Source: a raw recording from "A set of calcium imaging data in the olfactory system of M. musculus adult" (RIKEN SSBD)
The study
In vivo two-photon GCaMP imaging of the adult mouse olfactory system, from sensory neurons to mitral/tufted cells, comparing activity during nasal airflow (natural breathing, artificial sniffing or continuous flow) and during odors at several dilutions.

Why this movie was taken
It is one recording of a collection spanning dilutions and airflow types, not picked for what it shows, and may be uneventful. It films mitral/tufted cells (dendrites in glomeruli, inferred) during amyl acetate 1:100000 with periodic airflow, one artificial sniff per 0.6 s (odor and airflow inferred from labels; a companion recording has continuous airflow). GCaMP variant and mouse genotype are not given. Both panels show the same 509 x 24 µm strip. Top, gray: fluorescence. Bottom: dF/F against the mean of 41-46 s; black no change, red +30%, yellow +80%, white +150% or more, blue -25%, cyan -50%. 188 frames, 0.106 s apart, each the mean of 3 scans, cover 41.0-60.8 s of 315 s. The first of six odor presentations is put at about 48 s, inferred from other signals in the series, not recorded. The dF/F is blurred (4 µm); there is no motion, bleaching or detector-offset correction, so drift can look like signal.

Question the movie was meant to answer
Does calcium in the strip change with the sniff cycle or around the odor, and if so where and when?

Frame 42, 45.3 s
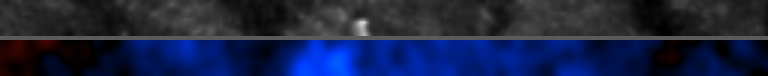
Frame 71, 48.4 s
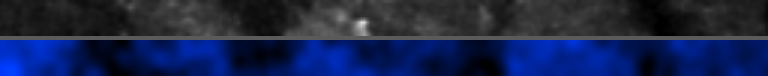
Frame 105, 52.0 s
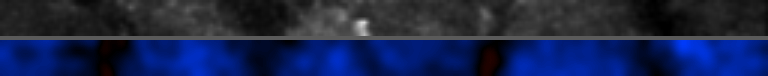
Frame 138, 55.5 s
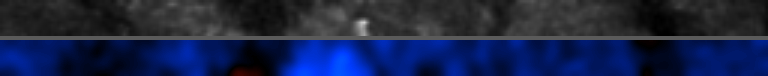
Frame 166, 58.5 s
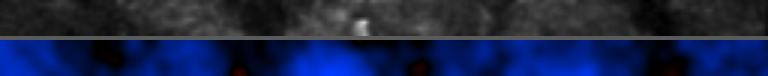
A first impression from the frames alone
Only the strongly driven glomeruli fall below baseline for about 2 s, while their sniff ripple persists. At 51.2, 51.7 and 52.2 s both strong responders are below their means while the large far patch is raised, so a strip-wide focus change is a poor explanation. The textured patch's time line still shows ripples during the low. This fits a reduced but not abolished input: receptor-neuron adaptation, presynaptic inhibition of their terminals, after-hyperpolarization or feedback inhibition (inference). The notes report no such dip in the continuous-flow companion, so pulsed airflow may be needed to reveal it, because ongoing sniff drive is what would be reduced.

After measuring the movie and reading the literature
Strongest odor responders go quiet after the odor
After one strong response to odor, two of two strongly responding spots in a mouse's smell center dimmed below their resting level for about two and a half seconds and followed each puff of air less, one of them much less, while most neighbors kept following it.

What could not be tested comes first: this clip holds one of six odor presentations, so repetition, cause and dependence on airflow type are open.

Mitral/tufted dendrites in glomeruli are filmed while air is pulsed through the nose every 0.6 s (measured period 0.599 s). At about 49 s odor makes two glomeruli, the textured patch and the far end, surge about threefold. The first reader saw these two then fall below baseline with their ripple persisting.

The dip is real in this presentation. Over four full sniffs, 2 of 2 strong responders lie at -16% and -22%, outside all pre-odor and later windows of equal length, as do 8 of 8 of their quarters against their own pre-odor minimum. The other five glomerulus-like regions range from -5.5 to +6.3%. Two of these five, center and spot, and a dark gap leave their narrow earlier ranges slightly, so only the large dip is confined to the responders.

The ripple claim needs correcting: amplitude falls to 60% (textured) and 42% (far end), while four airflow-driven neighbors keep 92-110%. The far end is clear, with 4 of 4 sniffs below the earlier range; the textured patch is weaker, 2 of 4. If dark-gap ripple is wholly haze, the far end keeps only 13%, but that is an assumption.

The favored reading is reduced drive, including part of the airflow drive, so missing sniff peaks lower the mean. It is incomplete: troughs fall by 10 and 12 points, the textured mean drops more than its ripple loss suggests, and its mean stays low after its ripple recovers. After-hyperpolarization or recruited inhibition fits those facts too.

Artefacts fit poorly. A bright blob hardly moves and neighbors show that air pulses continued. Averaging three scans blurs all sniffs alike and cannot remove ripple in two places only. An indicator undershoot should also follow the similar surge in the continuous-air companion, where the same glomeruli end at +2% and +10%. That contrast is one clip each with different resting brightness, and swings near -15% occur there in other regions.

The record has no paper; the likely one, Iwata et al. 2017 (citation; link inferred), could not be found. The nearest paper opened, PMC8059884, ties below-baseline calcium to reduced glutamate input. What remains as new is its appearance after strong excitation with loss of air-driven rhythm, in 2 of 2 glomeruli, once. I treat it as a new case of known adaptation or inhibition. The decisive step is to average all six presentations under each airflow and repeat in receptor terminals.

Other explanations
1. Mitral/tufted after-hyperpolarization or recruited inhibition without lost input: predicts lower troughs and smaller peaks; fits the textured patch well. About 0.3 as main cause.
2. Presynaptic inhibition of receptor terminals: same appearance as receptor adaptation; needs terminal imaging. About 0.2, as one source of lost drive.
3. Indicator or calcium-extrusion undershoot: should follow the comparable surge in continuous air and does not. About 0.08.
4. Focus or movement: bright blob stable, neighbors keep mean and ripple. About 0.04. The profile shift of -2.66 px at the patch/far-end border is the one contrary measurement; it is +2.15 px in the companion and probably reflects unequal brightness, inferred.
5. Airflow change when the odor valve closes: neighbors keep 92-110% of ripple. About 0.03.
6. Spontaneous slow fluctuation: in the companion, far-left reaches -15.5% and the large patch -14.1% over the same window length without dipping in the surge's wake by design, so swings of the textured patch's size occur; but not in these two glomeruli before odor. About 0.07.
7. Airflow-type contrast is trial or baseline difference (textured F0 0.234 vs 0.179), one clip each. About 0.5; concerns only the contrast.
Estimates overlap because 2 is part of the favored reading.

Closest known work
Nearest opened: PMC8059884 (passages): glutamate and calcium imaging of mitral/tufted glomeruli; sparse suppressive calcium responses often co-occur with glutamate below baseline, attributed to possible receptor-neuron adaptation, receptor-level inhibition or inhibited ongoing drive. Same: below-baseline calcium fitting reduced input. Differs: suppression measured from odor onset to 0.5 s after odor, not the aftermath of strong excitation with sniff ripple followed. Left as new: the post-burst dip plus ripple loss in 2 of 2 strong responders, one presentation.
PMC4585128 (passages): 30 s odor reduces later glomerular odor responses for minutes, attributed to receptor-neuron adaptation. Differs: long exposure, tested with odor.
PMC13116878 (passages): resting glomerular activity partly depends on nasal airflow; gives the resting drive that could be lost; no post-odor test seen.
PMC7378796 (passages): sniff-locked GCaMP in mitral/tufted cells and receptor terminals; no post-odor loss seen.
PMC6597857 (passages): suppression detectable by GCaMP only when ongoing activity is high.
PMC3610170 (passages): sniff responses habituate during odor; aftermath not found.
PMC4672005 (passages): adaptation over sniffs; cites Patterson 2013 (PMC3761593) on an odor 'afterimage', which could not be opened and may be closer.
PMC6397952 (passages): responses to concentration drops.

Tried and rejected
Whole-strip focus change and lateral shift; repeated frames and black clipping; display scaling (gray and color panels agree); valve-related loss of airflow (neighbors' ripple intact); surge size as the reason for the companion's missing dip (integrals similar). Rejected parts of the reader's statement: large patch raised (cycle mean -2.7%), ripple simply persisting (falls by 40-58%).

Narrowed after a further check: my earlier claim that sniff drive is 'largely lost' in both glomeruli. It holds for the far end (4 of 4 sniffs); in the textured patch only 2 of 4 sniffs are below the earlier range.

Raw-data handling: frames average three scans (0.106 s, 5-6 frames per sniff), which blurs peaks equally throughout and cannot create a selective dip or ripple loss; baseline is the 41-46 s mean, and a longer pre-odor baseline gives the same dip; detector offset is not subtracted, so percentages are not absolute and true falls may be larger; the excerpt hides five further presentations, the main weakness. Blur and spill-over probably explain the dip of dark gap 2 (inference). The first registration script failed. Spearman -0.72 between surge and dip is driven by two glomeruli and is not used as evidence of grading. Searches for a direct report found none.

